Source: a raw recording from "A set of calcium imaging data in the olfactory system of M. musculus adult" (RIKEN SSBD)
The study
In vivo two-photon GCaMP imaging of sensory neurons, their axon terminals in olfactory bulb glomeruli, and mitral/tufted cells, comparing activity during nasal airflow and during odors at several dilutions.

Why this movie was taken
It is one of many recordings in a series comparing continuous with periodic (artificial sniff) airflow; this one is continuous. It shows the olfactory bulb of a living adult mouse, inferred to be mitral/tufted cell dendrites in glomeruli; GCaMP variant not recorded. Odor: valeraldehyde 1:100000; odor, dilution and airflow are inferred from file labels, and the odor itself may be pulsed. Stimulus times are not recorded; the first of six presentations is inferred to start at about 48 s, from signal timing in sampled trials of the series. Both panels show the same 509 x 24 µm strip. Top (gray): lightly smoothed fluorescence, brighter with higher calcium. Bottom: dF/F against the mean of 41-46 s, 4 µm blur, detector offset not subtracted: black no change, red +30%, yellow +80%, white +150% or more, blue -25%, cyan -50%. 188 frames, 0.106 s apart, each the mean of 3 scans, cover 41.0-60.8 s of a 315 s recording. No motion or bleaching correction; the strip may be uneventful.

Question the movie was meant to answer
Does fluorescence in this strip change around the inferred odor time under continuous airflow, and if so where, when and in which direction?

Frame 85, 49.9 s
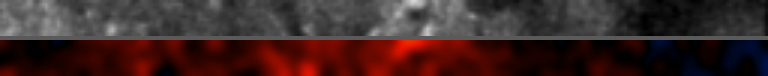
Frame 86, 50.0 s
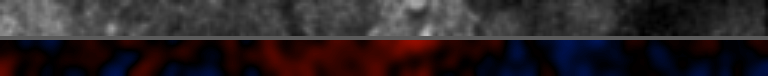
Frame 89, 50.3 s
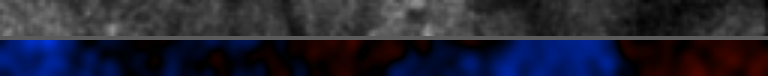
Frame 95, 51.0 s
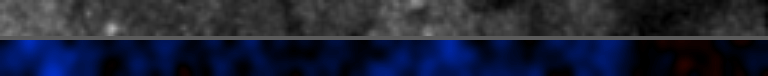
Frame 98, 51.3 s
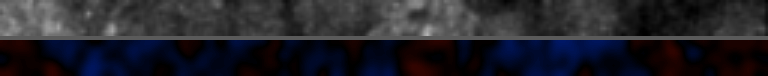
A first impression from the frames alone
Depth and duration of post-odor suppression do not follow strength of excitation. Frames: the far-end tufts respond weakly (about 57% then 30%) but are held about 10% below rest in two episodes, until about 53.1 s. The late-recruited neuropil reaches about 90% yet stays near baseline during the first episode. Inference: a simple burst after-hyperpolarization or calcium-extrusion undershoot should scale with the preceding excitation. The mismatch favours glomerulus-specific inhibition, perhaps from neighbouring glomeruli through short-axon cells, or loss of a tonic airflow or sensory drive that differs between glomeruli.

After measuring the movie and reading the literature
One weakly excited glomerulus dips long after odor
After one brief odor pulse, one weakly excited glomerulus in a mouse olfactory bulb stayed below its resting calcium level for almost three seconds, while more strongly excited tissue next to it did not dip; the cause is unknown.

What cannot be tested comes first. Each file holds one of six presentations, so the finding rests on one trial here and one in a second movie, in about five glomerular units, with no odor-free control, inhibitor, sensory-terminal recording or calcium-insensitive reference.

Within this trial the observation holds for one glomerulus. The weakly excited far-end tufts (peak 51-69%) lie 6-9% below rest for frames 87-115 in all three sub-regions, while neuropil nearby, which peaked at 91%, stays within about 1%. The difference, -5.7% then -8.4%, is outside every equal window elsewhere (minimum -3.0%) and survives regression on in-plane motion. Per unit response the far end undershoots by 0.60, two stronger units by 0.14 and the neuropil by nothing. The claimed two episodes are not separable from ongoing fluctuation.

The general statement is weaker. Leave out the far end and the dip does follow response size in the remaining five regions (rho -0.90). In the periodic movie response and dip are again poorly related across five units (rho 0.10), but the far end does not dip more than neuropil, and its dip vanishes after motion regression, which may also remove real sniff-locked activity.

What sets the dip? In the continuous movie it ranks with how strongly each region follows artificial sniffs in the other recording: -0.95 over eight regions, -0.90 over five units with or without detector offset, which is not significant (p 0.083). Sniff-locked amplitude falls during the periodic dip in seven of eight regions, by 40% on the gap side. This leans toward a temporary loss of airflow or other ongoing drive. Against it, the proportional loss does not rank with the dip: the far end loses 10-16%, the neuropil 21%, and black subtraction weakens the correlation to -0.64 and -0.38. Spontaneous neuropil activity, slower decay, intrinsic dips that differ between glomeruli and lateral inhibition all remain possible. Short-axon cells were not tested.

Processing is unlikely to have made the far-end dip in this movie: three-scan averaging and a 4 um blur are small against the effect, clipping is at most 1%, and the offset cancels in the ratios. The excerpt and choice of baseline do affect depth, since part is lasting drift, and axial motion is unchecked.

Nearest opened paper is PMC13116878, on airflow-dependent resting activity that differs between glomeruli. What is left as new is comparing it with the post-odor dip, a lead from two trials. The probable source paper (Iwata 2017, cited) could not be read.

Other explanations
1. Residual odor calcium hides the dip in strongly driven regions (about 15%). For: neuropil and gapL stay above 20% of peak until 49.78 s, far end until 49.57-49.68 s. Against: 0.1-0.2 s later only; gap side, with a larger response, dips at once; mismatch lasts to 53 s.
2. Spontaneous activity fills in the neuropil dip (about 20%). For: neuropil is +2.4% in frames 102-115, above its null maximum of 1.3%, and dips 3% in the periodic movie. Against: does not explain far end versus gapL (-0.60 against -0.14 per response).
3. Interglomerular inhibition, e.g. short-axon cells (about 15%, overlaps the main explanation). For: the weak far end dips most per response. Against: strongly driven gap side also dips; nothing measured on interneurons.
4. Intrinsic after-hyperpolarization or calcium extrusion with gain differing by glomerulus (about 15%). Only a common proportional undershoot is contradicted; excluding the far end, dip does follow response (rho -0.90).
5. Motion, baseline drift or offset (about 10% here; higher for the periodic far end). Against here: survives motion regression, and ratios are offset-free. Slow axial motion is untested.

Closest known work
Nearest opened: PMC13116878 (passages): glomeruli differ stably in basal activity, partly driven by airflow-evoked sensory firing. Same: glomerulus-specific, airflow-dependent rest. Differs: no post-odor dip compared with airflow drive in the passages read. Left as possibly new: that comparison, from two trials.
PMC11908152 (passages): heterogeneous excitation and suppression of M/T glomeruli, modeled with intra- and interglomerular inhibition. Differs: concentration dependence; passages read do not treat dips after offset.
PMC6597857 (passages): inhalation-linked suppression in mitral/tufted cells, detectability dependent on baseline activity. Differs: single cells.
PMC6367436 (passages): sparse lateral inhibition; baseline rate uncorrelated with percentage of inhibitory spots. Differs: optogenetic mapping.
PMC5719977 (passages): mitral-cell adaptation to prolonged background odor.
PMC4585128 (abstract only): habituation reflecting reduced sensory input. Differs: 30 s stimulus, next-odor response.
PMC3578271 (abstract only): juxtaglomerular neurons code odor offset.

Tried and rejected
Common proportional undershoot: contradicted in this trial by the far end and neuropil (ratios -0.60 to 0.00), but it fits the remaining regions in rank. Duplicated frames and strip-wide dimming: rejected. In-plane motion as cause here: rejected (far end -5.2 to -4.9%); in the periodic movie it could not be rejected for the far end. Two far-end episodes: not supported. Far end versus neuropil as a repeat in the periodic movie: failed. Dip tracking fractional sniff loss: failed (rho -0.10). Column-wise correlations not used: neighboring columns are not independent. First motion script failed, rerun in a check. Periodic values have caveats: 11% of gapL response pixels clip at +150% and 5% of farB dip pixels are at or below -25%.

